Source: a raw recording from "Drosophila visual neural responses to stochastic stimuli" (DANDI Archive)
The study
The authors image neurons of the motion-detection circuit in the optic lobe of living fruit flies by two-photon microscopy during visual stimulation. They alter ion channel expression in single cell types to ask how the timing of excitatory and inhibitory inputs relates to the speed tuning of motion detection.

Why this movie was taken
It is from a female control fly with no manipulation listed (Tm3_GC6f), part of a set that also has flies with slowpoke potassium channel knockdown or overexpression in Tm3. Tm3 neurons are excitatory medulla inputs to the direction-selective T4 cells. They carry GCaMP6f (brighter when calcium rises). One greyscale fluorescence panel. Excerpt of raw frames 4425-5204 of 10105, 4 averaged per movie frame: 195 frames, about 0.31 s apart, 0 to 59.69 s, assuming 13 Hz (the series header says 3 Hz, taken to be an error). 1 px smoothing, fixed contrast, enlarged 2x. Stored frames appear already motion-corrected, so black margins or jumps can occur; bleaching is not corrected. Horizontal stripes or uniform flicker are probably stray stimulus light. The stimulus during this clip and its times are not stored. Scale not recorded; the picture may be rotated or mirrored. No structures are labelled.

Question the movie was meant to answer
Does calcium in control Tm3 neurons change over time during a visual stimulus session, and if so where and how fast?

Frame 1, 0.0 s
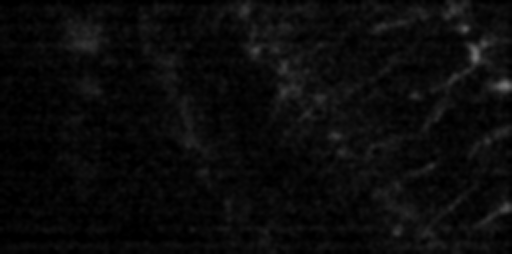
Tm3 neurons carry brightness-increase (ON) signals through the fly's optic lobe. From other work, each Tm3 cell spans medulla columns, with dendrites in the outer layers, where L1 and other lamina inputs contact it, and an axon that gives off terminals in the deep medulla and continues to the lobula. Light increments reduce the glutamate that Tm3 dendrites receive, and both glutamate- and GABA-gated chloride channels, spread over several synapses, are needed to turn this into an ON response (PMC6845231). Tm3 then depolarises, calcium enters through voltage-gated channels, and acetylcholine released in layer M10 excites T4 dendrites. T4 compares this fast excitation with differently timed inputs to compute direction. Slowpoke, a calcium-activated potassium channel, should help repolarise the cell and so shape its response timing; this control fly shows Tm3 with that channel unaltered.

GCaMP6f reports calcium here, though resting brightness also depends on how much indicator and membrane lie in the focal plane. Tm3 neurites run as thin, roughly parallel oblique processes on one side, one of them branching below a bright swelling, while fainter, patchy bands cross the field beyond them. The bands are probably layered arbors and the thin processes connecting neurites, but no layer is labelled. Most of the population is dim, consistent with low calcium, although a single frame cannot distinguish rest from weak activity. The brightest swellings could be active sites or simply thicker neurite.

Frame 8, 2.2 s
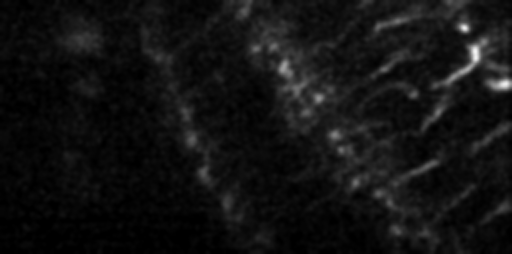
Tm3 neurons have switched together from low to raised calcium, probably because a shared visual input depolarised them and opened voltage-gated calcium channels. GCaMP6f stays dim until about 1.5 s, then climbs by 1.8 s and further by 2.2 s, in the oblique neurites and in puncta along both bands, to two to three times its starting level. Structures keep their positions, and the diffuse patch beyond the second band gains only about a third, which argues against a gain change or stray light as the main cause.

The near-simultaneous rise in neurites and bands suggests that depolarisation reaches much of each cell, although 0.3 s sampling cannot show where it starts. The puncta are probably varicosities or terminals, where calcium would promote acetylcholine release. The dim start now looks like low calcium, and the bright swelling rises along with its thin branch, so it is not a lone active site. The horizontal striping disappears in the same sample in which calcium clearly begins to rise, hinting at a stimulus change, but the trigger remains unknown.

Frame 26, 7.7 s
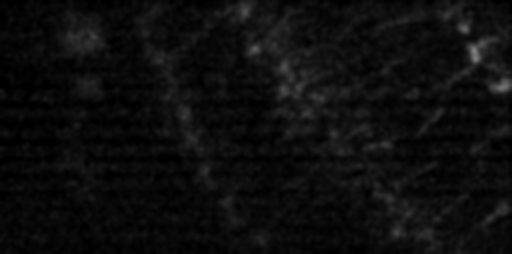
Tm3 neurons hold calcium high for roughly five seconds, then lose most of it within about a second, as expected if a sustained visual drive ends and the cells repolarise. GCaMP6f is strongest around 5.8 to 6.8 s; by 7.7 s the branched neurite, its swelling and most puncta in both bands have dimmed together. The plateau is not smooth: neurites and both bands dip together for a single sample at 3.1 and 4.6 s, by up to about 30%. The diffuse patch persists through the final fall, so a general loss of signal is unlikely.

Closing voltage-gated channels would stop calcium entry while pumps and buffers clear the remainder; potassium channels such as slowpoke probably help, but this movie cannot isolate their role. Indicator decay also limits how fast the fall can appear. While calcium is high, the empty background brightens and darkens irregularly, probably stray light from a changing stimulus, and both dips fall in dark moments. The dips are several times larger than the background change, so they may include real calcium loss when light dims, as an ON cell would show. Regular striping returns at 6.5 to 6.8 s, just before calcium falls, supporting a link to stimulus epochs.

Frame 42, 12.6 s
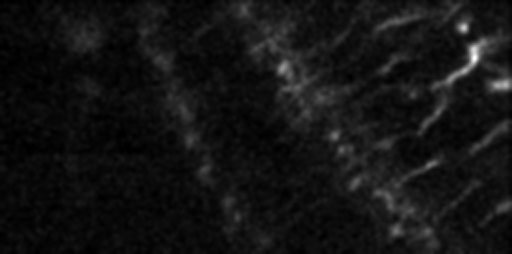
Tm3 neurons finish repolarising, stay at low calcium for about three seconds, then depolarise together again. GCaMP6f falls further by 8.6 s and stays dim until 11.4 s. It begins to rise in neurites and both bands at 11.7 s, and by 12.6 s the branched neurite, its swelling and their neighbours are far brighter. This recovery rules out bleaching as the cause of the earlier fall. The diffuse patch gains far less, so a gain change is unlikely.

The two onsets lie about 10 s apart, probably reflecting repeated visual epochs, though two cycles cannot establish a rhythm. Striping again disappears as the rise begins at 11.7 s, and the background then fluctuates slowly instead. If both are stray stimulus light, the low state belongs to steady light and the high state to changing light of similar average brightness, so contrast is a better candidate drive than a brightness step. The far band gains less signal in absolute terms, but relative to the level each structure reaches, neurites and bands pass halfway within about 0.2 s of each other, so no compartment clearly leads.

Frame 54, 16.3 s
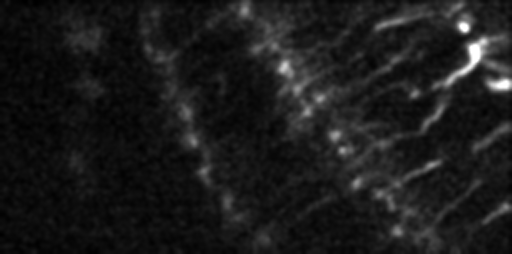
Tm3 neurons hold calcium high through this interval, nearly five seconds after the second onset, which resembles the first sustained episode and suggests that their visual drive continues. GCaMP6f gains about a third more in the swelling by 12.9 to 13.2 s, then fluctuates around that level and reaches a maximum in the branched neurite and its neighbours at 16.3 s. Continued calcium entry, balanced by pumps and buffers, would produce such a plateau. At the terminals it could sustain acetylcholine release, though release is not measured.

Neurites and both bands dip together at 13.8, 14.8 and 15.7 s, mostly by 10 to 30%, and the background is darker in the same samples. In the first band the loss is several times the background change, so added stray light cannot explain it. Calcium probably falls briefly when the stimulus dims and recovers when it brightens, which fits an ON cell, though the indicator and 0.3 s sampling blur these steps. The far band's puncta brighten with the rest at 16.3 s, when the background is also bright, weakening the earlier idea that fine processes settle sooner than neurites.

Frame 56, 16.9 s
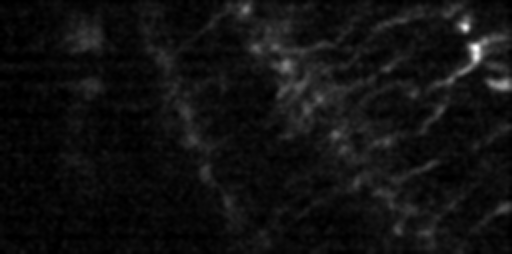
Tm3 neurons lose calcium together again within about 0.6 s, about five seconds after the second onset, repeating the first episode's length and probably marking the end of another sustained visual drive. GCaMP6f slips slightly by 16.6 s and clearly by 16.9 s in the branched neurite, its neighbours and the puncta of both bands. As calcium entry falls, pumps and buffers should lower what remains, with indicator unbinding limiting the apparent speed. Acetylcholine release onto T4 would probably fall too.

By 16.9 s the thinner neurites have lost about half of their signal but are still clear, while the swelling has lost about a third. Thin processes may clear calcium a little faster, but the swelling was partly at display saturation, which hides its early loss. The diffuse patch persists, arguing against a gain change. Striping reappears as calcium begins to fall, at 16.6 s, and the irregular background changes stop. This strengthens the link with stimulus epochs: the fall begins when a changing stimulus probably gives way to steady light.

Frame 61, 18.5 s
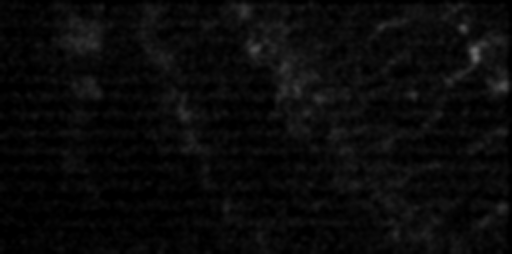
Tm3 neurons finish this second calcium decline and return to a low state like the one between the two episodes. GCaMP6f falls steeply until about 17.5 s in the branched neurite, its neighbours and both bands, then only creeps down to 18.5 s. A fast phase followed by a slow tail is what clearance by pumps and exchangers would produce once entry has largely stopped, because removal slows as calcium nears rest. Slow unbinding from the indicator probably adds to the tail, so the membrane may have repolarised sooner.

The thin neurites mostly sink towards background by 17.8 s. The swelling dims strongly too and keeps only a modest glow, so its greater indicator content may explain its persistence without slower clearance. The diffuse patch fades only slightly, and striping strengthens as calcium falls, as it did after the first episode.

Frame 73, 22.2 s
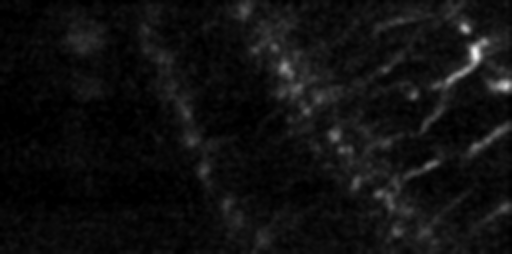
Tm3 neurons stay at low calcium until at least 21.5 s, about four seconds after the steep fall ended, then depolarise together for a third time. By 22.2 s GCaMP6f has risen sharply in the branched neurite, its swelling, neighbouring neurites and puncta of both bands, while the diffuse patch hardly brightens, again arguing against a gain change. Onsets near 1.8, 11.7 and 22 s now make a repeated visual epoch of about 10 s more likely than spontaneous activity, and the cells rise strongly each time without obvious fatigue.

Striping varies from sample to sample but persists through 21.2 s, is partial at 21.5 s and is gone at 21.8 s, when the first small rise in calcium appears. As at the first two onsets, the stimulus change and the calcium rise therefore fall within about one 0.3 s sample of each other. From other work, Tm3 responds to light within a fraction of a second, so the stimulus change that ends the striping is itself a sufficient trigger for calcium entry, and no later event needs to be assumed.

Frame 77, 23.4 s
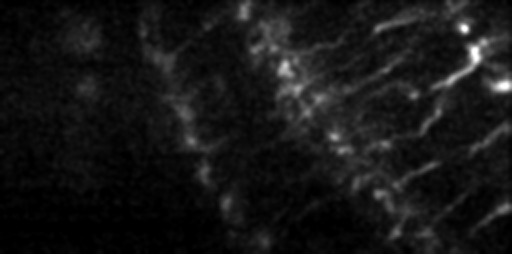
Tm3 neurons keep calcium high after the third onset and probably add more, as expected if the visual drive continues and entry still outpaces clearance. GCaMP6f gains only slightly at 22.5 s, then builds from 22.8 to 23.4 s in puncta of both bands, the lower thin branch and the swelling. In the swelling this gain is much smaller than the initial jump, but in the first band it is about as large, so the bands take roughly a second to fill, which fits an approach to plateau while the indicator itself takes time to load.

The gain is uneven: some lower oblique neurites hardly brighten. The background also brightens from 22.8 s, so fine processes between the bands and the small patch beyond the far band look clearer partly through added stray light. That addition is well below the first band's gain, and brighter light should itself drive an ON cell. The uneven brightening still cannot be read as differences in calcium entry between cells. If these puncta are terminals, sustained calcium there could keep acetylcholine release going.

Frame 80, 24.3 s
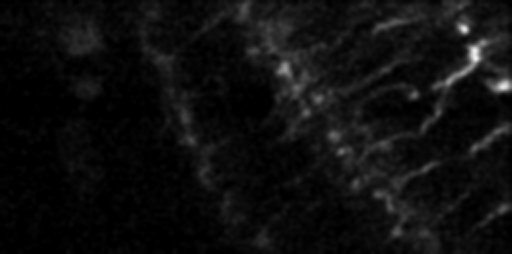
Tm3 neurons go through a brief, shared dip in calcium signal about two seconds after the third onset, without leaving the high state. GCaMP6f falls from 23.4 to 24.0 s by about 15% in the swelling, 30% in the branched neurite and 25 to 40% in the edge neurites, lower branch and both bands; at 24.3 s the bands are still falling slightly while the branched neurite has begun to recover. The earlier episodes ended with a fall to near rest, about five seconds after onset, so the visual drive has probably not ended.

The background darkens at 24.0 and 24.3 s, as it did in the earlier dips. A dimmer stimulus would let ON cells repolarise briefly and calcium entry fall, and reduced stray light exaggerates the loss. Local channel inactivation or slowpoke opening in the puncta is not needed, because neurites dip as well. The swelling's smaller change could reflect its thickness or display saturation. The diffuse patch also dims slightly, as expected from less stray light, so a small focus change cannot be excluded.

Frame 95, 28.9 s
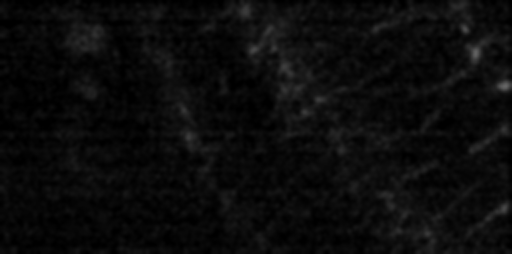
Tm3 neurons end their third calcium episode about five seconds after its onset, like the first two, so a visual drive that repeats about every 10 s now looks more likely. GCaMP6f stays high in the branched neurite and both bands at 26.5 s, loses much of its signal by 27.4 s, then declines more slowly to a low level by 28.9 s. This again fits calcium entry falling as the cells repolarise, while pumps, buffers and slow indicator unbinding set the tail. The diffuse patch persists, arguing against a general loss of signal.

First-band puncta are bright again by 24.6 to 24.9 s, so their fading at 24.3 s was temporary and gives little support to lasting adaptation or channel inactivation. Further shared dips at 25.2 and 26.2 s, again with a darker background, fit calcium following moment-to-moment changes in the stimulus, though small focus or offset changes may add to them. Striping reappears at 26.5 s, before the clear fall, as in the earlier episodes.

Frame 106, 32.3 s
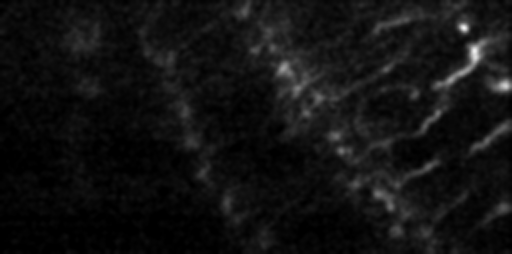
Tm3 neurons stay at low calcium until about 31.4 s, then depolarise together for a fourth time. GCaMP6f rises slightly in the branched neurite at 31.7 s and jumps by 32.3 s in that neurite, its neighbours and first-band puncta, with a smaller gain in the far band. The diffuse patch gains little, so a gain change remains unlikely. Onsets near 1.8, 11.7, 22 and 32 s make a regular visual epoch the best explanation, and a response that returns this strongly suggests the cells recover fully between epochs.

The 31.7 s rise is probably the first calcium entry: striping disappears in that same sample and the background is slightly darker than before, so added stray light would not brighten the neurite. As at the earlier onsets, the stimulus change and the start of the response fall within about 0.3 s, too close to measure the latency. The thin curved process with a small swelling reappears as its own calcium rises with the rest.

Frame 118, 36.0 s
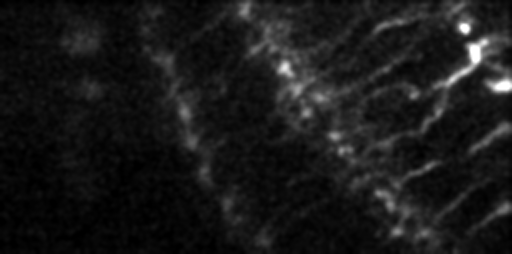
Tm3 neurons hold calcium high nearly four seconds into the fourth episode and keep accumulating it, so the visual drive probably continues. GCaMP6f climbs from 32.9 s in the branched neurite's swelling, the neighbouring bright process, the lower branch and the puncta of both bands alike, and is strongest by 34.8 to 36.0 s; the first band gains about a third over this time. The first two episodes also peaked late, so a slow build after the initial jump may be a property of the response.

Because thin and thick compartments build together, the build is unlikely to come only from thick neurites filling slowly. A drive that grows with the stimulus sequence, slow channel or network changes, or gradual loading of the indicator would affect the whole cell; intracellular release is possible but untested. Part of the swelling is at display saturation, hiding any final plateau there. All compartments dip by roughly 5 to 20% at 33.8 s while the background is darker, again resembling a brief calcium loss during a dim moment of the stimulus.

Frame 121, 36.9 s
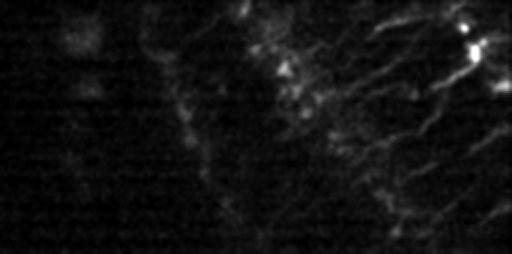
Tm3 neurons begin their fourth shared loss of calcium, about five seconds after onset, so the end of each episode now recurs about every 10 s, as the onsets do. This makes it likely that the stimulus ends the response, rather than the cells gradually fatiguing. GCaMP6f holds at 36.3 s, slips in both bands, the lower thin branch and the branched neurite at 36.6 s, and falls further by 36.9 s, including in edge neurites and the bright neighbouring process. Calcium entry has probably dropped as the cells repolarise, leaving pumps and buffers to remove the rest.

The thin branch and far band fade before the swelling, which would fit faster clearance where membrane is large relative to volume. However, part of the swelling is still at display saturation, so its early loss could be hidden. The diffuse patch persists, arguing against a gain change. Striping returns at 36.6 s with the first decline, again tying it to stimulus epochs.

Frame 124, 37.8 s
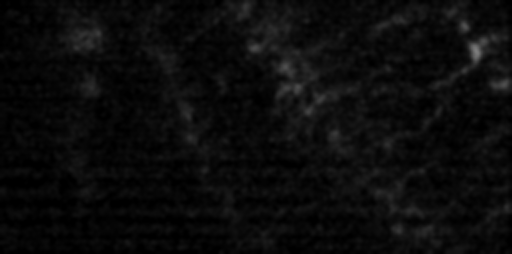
Tm3 neurons carry the fourth calcium decline through its steep phase, with most of the signal lost within about 1.2 s of the first slip at 36.6 s, much as in earlier episodes. GCaMP6f falls at every step in the branched neurite's swelling, which leaves display saturation by 37.2 s and is only modestly bright by 37.8 s. The bright neighbouring process and edge neurites dim with it. Calcium entry has probably largely stopped, so the pace reflects clearance plus indicator unbinding, which itself takes a few tenths of a second.

The swelling's steep loss once it is no longer saturated weakens the earlier suggestion that thick neurites clear calcium much more slowly; it passes its half-level only about 0.3 to 0.4 s after the thin branch, and the display limit probably hid part of its early fall. First-band puncta keep a faint glow, which could be residual calcium or simply dense indicator. The diffuse patch persists, and striping is present again as calcium falls.

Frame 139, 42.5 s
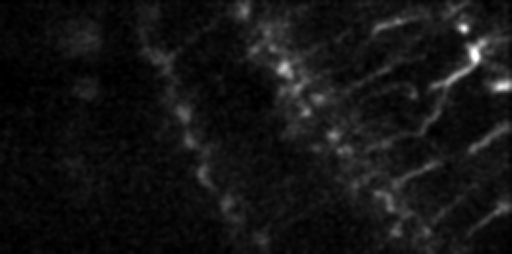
Tm3 neurons sink to their lowest calcium of this cycle, then depolarise together for a fifth time. GCaMP6f keeps fading slowly in the branched neurite's swelling and first-band puncta until about 40 s, so the glow at 37.8 s was probably partly residual calcium or indicator still unbinding. It rises modestly by 41.8 s and strongly by 42.5 s in neurites and both bands, while the diffuse patch hardly brightens. The onset again comes about 10 s after the last, strengthening the case for a repeating visual epoch.

At 41.8 s the branched neurite is a little ahead, but the swelling and both bands have each made roughly a quarter of their eventual rise, so depolarisation reaches neurites and bands within one sample. Striping persists through 41.2 s, weakens at 41.5 s and is gone at 41.8 s, when calcium starts to rise. The stimulus change and the response are again too close together to separate at this sampling rate.

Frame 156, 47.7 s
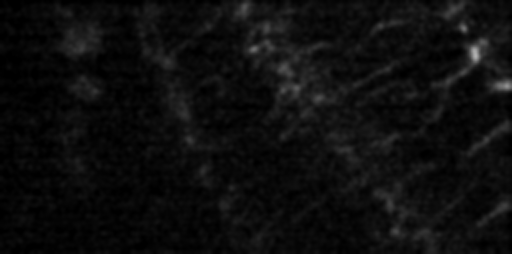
Tm3 neurons complete a fifth calcium episode, holding calcium high for about four to five seconds and then losing most of it between 46.8 and 47.7 s. The decline again comes about 10 s after the previous one, so a repeating stimulus epoch remains the best explanation. GCaMP6f in the branched neurite's swelling builds after onset and stays partly at display saturation through 46.8 s, consistent with continued calcium entry. The thin curved process and lower branch fluctuate around a plateau, dipping with the bands at 45.8 s when the background darkens. By 47.7 s these neurites and the brightest puncta in both bands have dimmed together, as expected when repolarisation cuts entry and clearance continues.

Striping returns at 46.8 s, while calcium is still high, as at the earlier endings. The two diffuse patches beyond the far band dim only slightly as Tm3 neurites fade, which argues against general signal loss; they may be cell bodies or autofluorescent tissue. Some first-band puncta and fine processes between the bands stay faintly visible, so the fall looks uneven.

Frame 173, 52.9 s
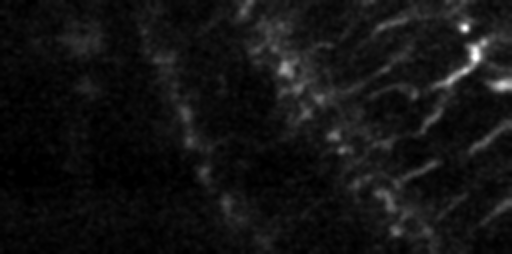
Tm3 neurons clear the rest of the fifth episode's calcium, rest near their minimum, then depolarise together a sixth time. GCaMP6f in the branched neurite's swelling falls until about 50.2 s, stays low at 51.1 s, gains slightly at 51.4 to 51.7 s, jumps by 52.0 s and climbs again by 52.9 s, along with edge neurites and puncta of both bands. Six onsets about 10 s apart make a repeating stimulus by far the best explanation. The strong return suggests that channels and calcium stores of the cell are not lastingly exhausted.

This rise is slower than most, partly because it is interrupted at 52.6 s, when neurites, bands and both diffuse patches dim together. Since the patches share this dip, a brief focus or brightness change may contribute, and it need not be calcium. Striping is strong at 51.1 s, weaker at 51.4 s and gone at 51.7 s, so its loss again comes within about a sample of the first calcium rise. The patches are back to their earlier brightness or above by 52.9 s, so they show no lasting opposite response.

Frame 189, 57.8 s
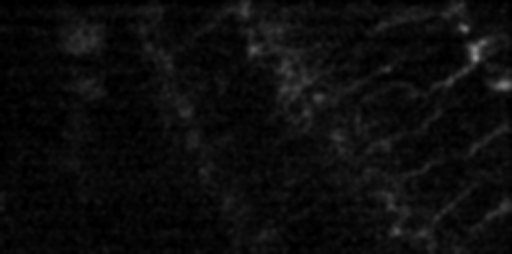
Tm3 neurons complete a sixth calcium episode, holding calcium high for about five seconds and then losing most of it between 56.9 and 57.8 s, about 10 s after the fifth decline. GCaMP6f in the branched neurite, its neighbours and both bands climbs to a maximum at 53.8 s, stays somewhat lower but raised through 56.9 s, and has fallen in all of them by 57.8 s. Calcium entry probably drops as the visual drive ends and the cells repolarise, leaving pumps and buffers to clear the remainder.

This early maximum weakens the earlier suggestion that a slow build is a property of the response. The later sag could be mild adaptation or channel inactivation, but a stimulus that changes differently in each epoch would also move the peak. Bands and most neurites dip again at 56.0 to 56.3 s, when the background is dark, and recover before the final fall. Striping returns by 56.9 s, before the clear fall, as at earlier endings.

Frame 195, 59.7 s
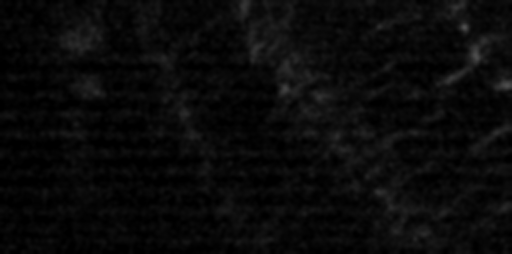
Tm3 neurons clear the last of the sixth episode's calcium slowly and end the clip near their low state, with no new depolarisation. GCaMP6f in the branched neurite's swelling slips gradually from 57.8 s, with a brief hold around 59.1 s, and is dim by 59.7 s; puncta in both bands also fade, the far band's nearly to background. This tail follows the steep loss before 57.8 s, as in earlier cycles, and fits little remaining entry, with pumps, exchangers and slow indicator unbinding setting the pace.

The two diffuse patches persist, arguing against general signal loss, and the striping continues, as expected if the stimulus is again steady. Thin neurites and the lower branch come and go between samples near the noise level, so they do not show separate calcium events. Over the minute, calcium in these control neurons rose six times, about 10 s apart, mostly within 0.8 to 1.6 s and across neurites and both bands, stayed high for about five seconds with brief shared dips, then fell quickly before a slow tail.

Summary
Tm3 neurons relay brightness-increase signals from the outer medulla to deeper layers, where their acetylcholine excites T4 motion detectors. In this control fly, Tm3 calcium alternated between low and high states through six episodes. Rises began near 1.8, 11.7, 22, 32, 42 and 52 s, in neurites and both bands of puncta. Each high state lasted about five seconds and carried brief shared dips. Most signal was then lost within about a second, around 7, 17, 27, 37, 47 and 57 s, followed by a slower tail.

A shared visual drive probably depolarised the cells and held calcium channels open. When it ended, repolarisation would cut entry, leaving pumps, buffers and indicator unbinding to set the fall. Strong recovery each time rules out bleaching as the cause of the declines and argues against lasting fatigue. Two diffuse patches changed by only about a fifth while neurites and bands rose two- to fourfold, so a general gain change is unlikely. Acetylcholine release, membrane voltage and slowpoke activity were not measured.

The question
Yes, calcium in control Tm3 neurons changes repeatedly, but the movie answers only partly because stimulus times are missing. The branched neurite, its swelling, neighbouring neurites and puncta of both bands all take part and pass half of each rise within a few tenths of a second of one another. They are dim at 0.0 s, and bright at 2.2, 12.6, 22.2, 32.3, 42.5 and 52.9 s. At 16.9 s they are still bright though already falling, and they are low again by 28.9 and 59.7 s; 37.8 s catches a late steep decline. Rises from 10 to 90% mostly take about 0.8 to 1.6 s and most of each fall about 1 s, limited by sampling and indicator speed. Stray light suggests when the stimulus changed: its regular striping ends within about 0.3 s of each calcium rise and returns up to about 0.6 s before each clear fall. Latency is therefore short but not resolved. Display saturation, small focus changes and stray light limit comparison between compartments.

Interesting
First, calcium stays high for about five seconds, although Tm3 responds transiently to light flashes in other work (PMC6845231). The background has about the same mean brightness in both states but fluctuates much more when calcium is high, so repeated brightness changes could merge into a plateau through slow calcium clearance and GCaMP6f. The plateau is clear; its cause is a guess. Faster imaging, or voltage imaging, aligned to the stimulus record would test it.

Second, within the plateaus calcium tends to be higher in bright moments, and in the bands it is also higher one sample later. The changes exceed what stray light adds to dark tissue, and two other control recordings, one from this fly, show the same direction. This supports an ON response to a fluctuating stimulus, but indirectly, because light was inferred from the background. Photodiode recordings with separate steps, flicker and motion would test it.

Third, the plateau's shape differs between episodes: the fourth builds to a late peak in thin and thick compartments alike, while the sixth peaks early and sags. A different stimulus sequence in each epoch, or slow adaptation, could do this better than neurite thickness. Confidence is low. Repeating one identical sequence, without saturation and with a calcium-insensitive reference dye, would test it.

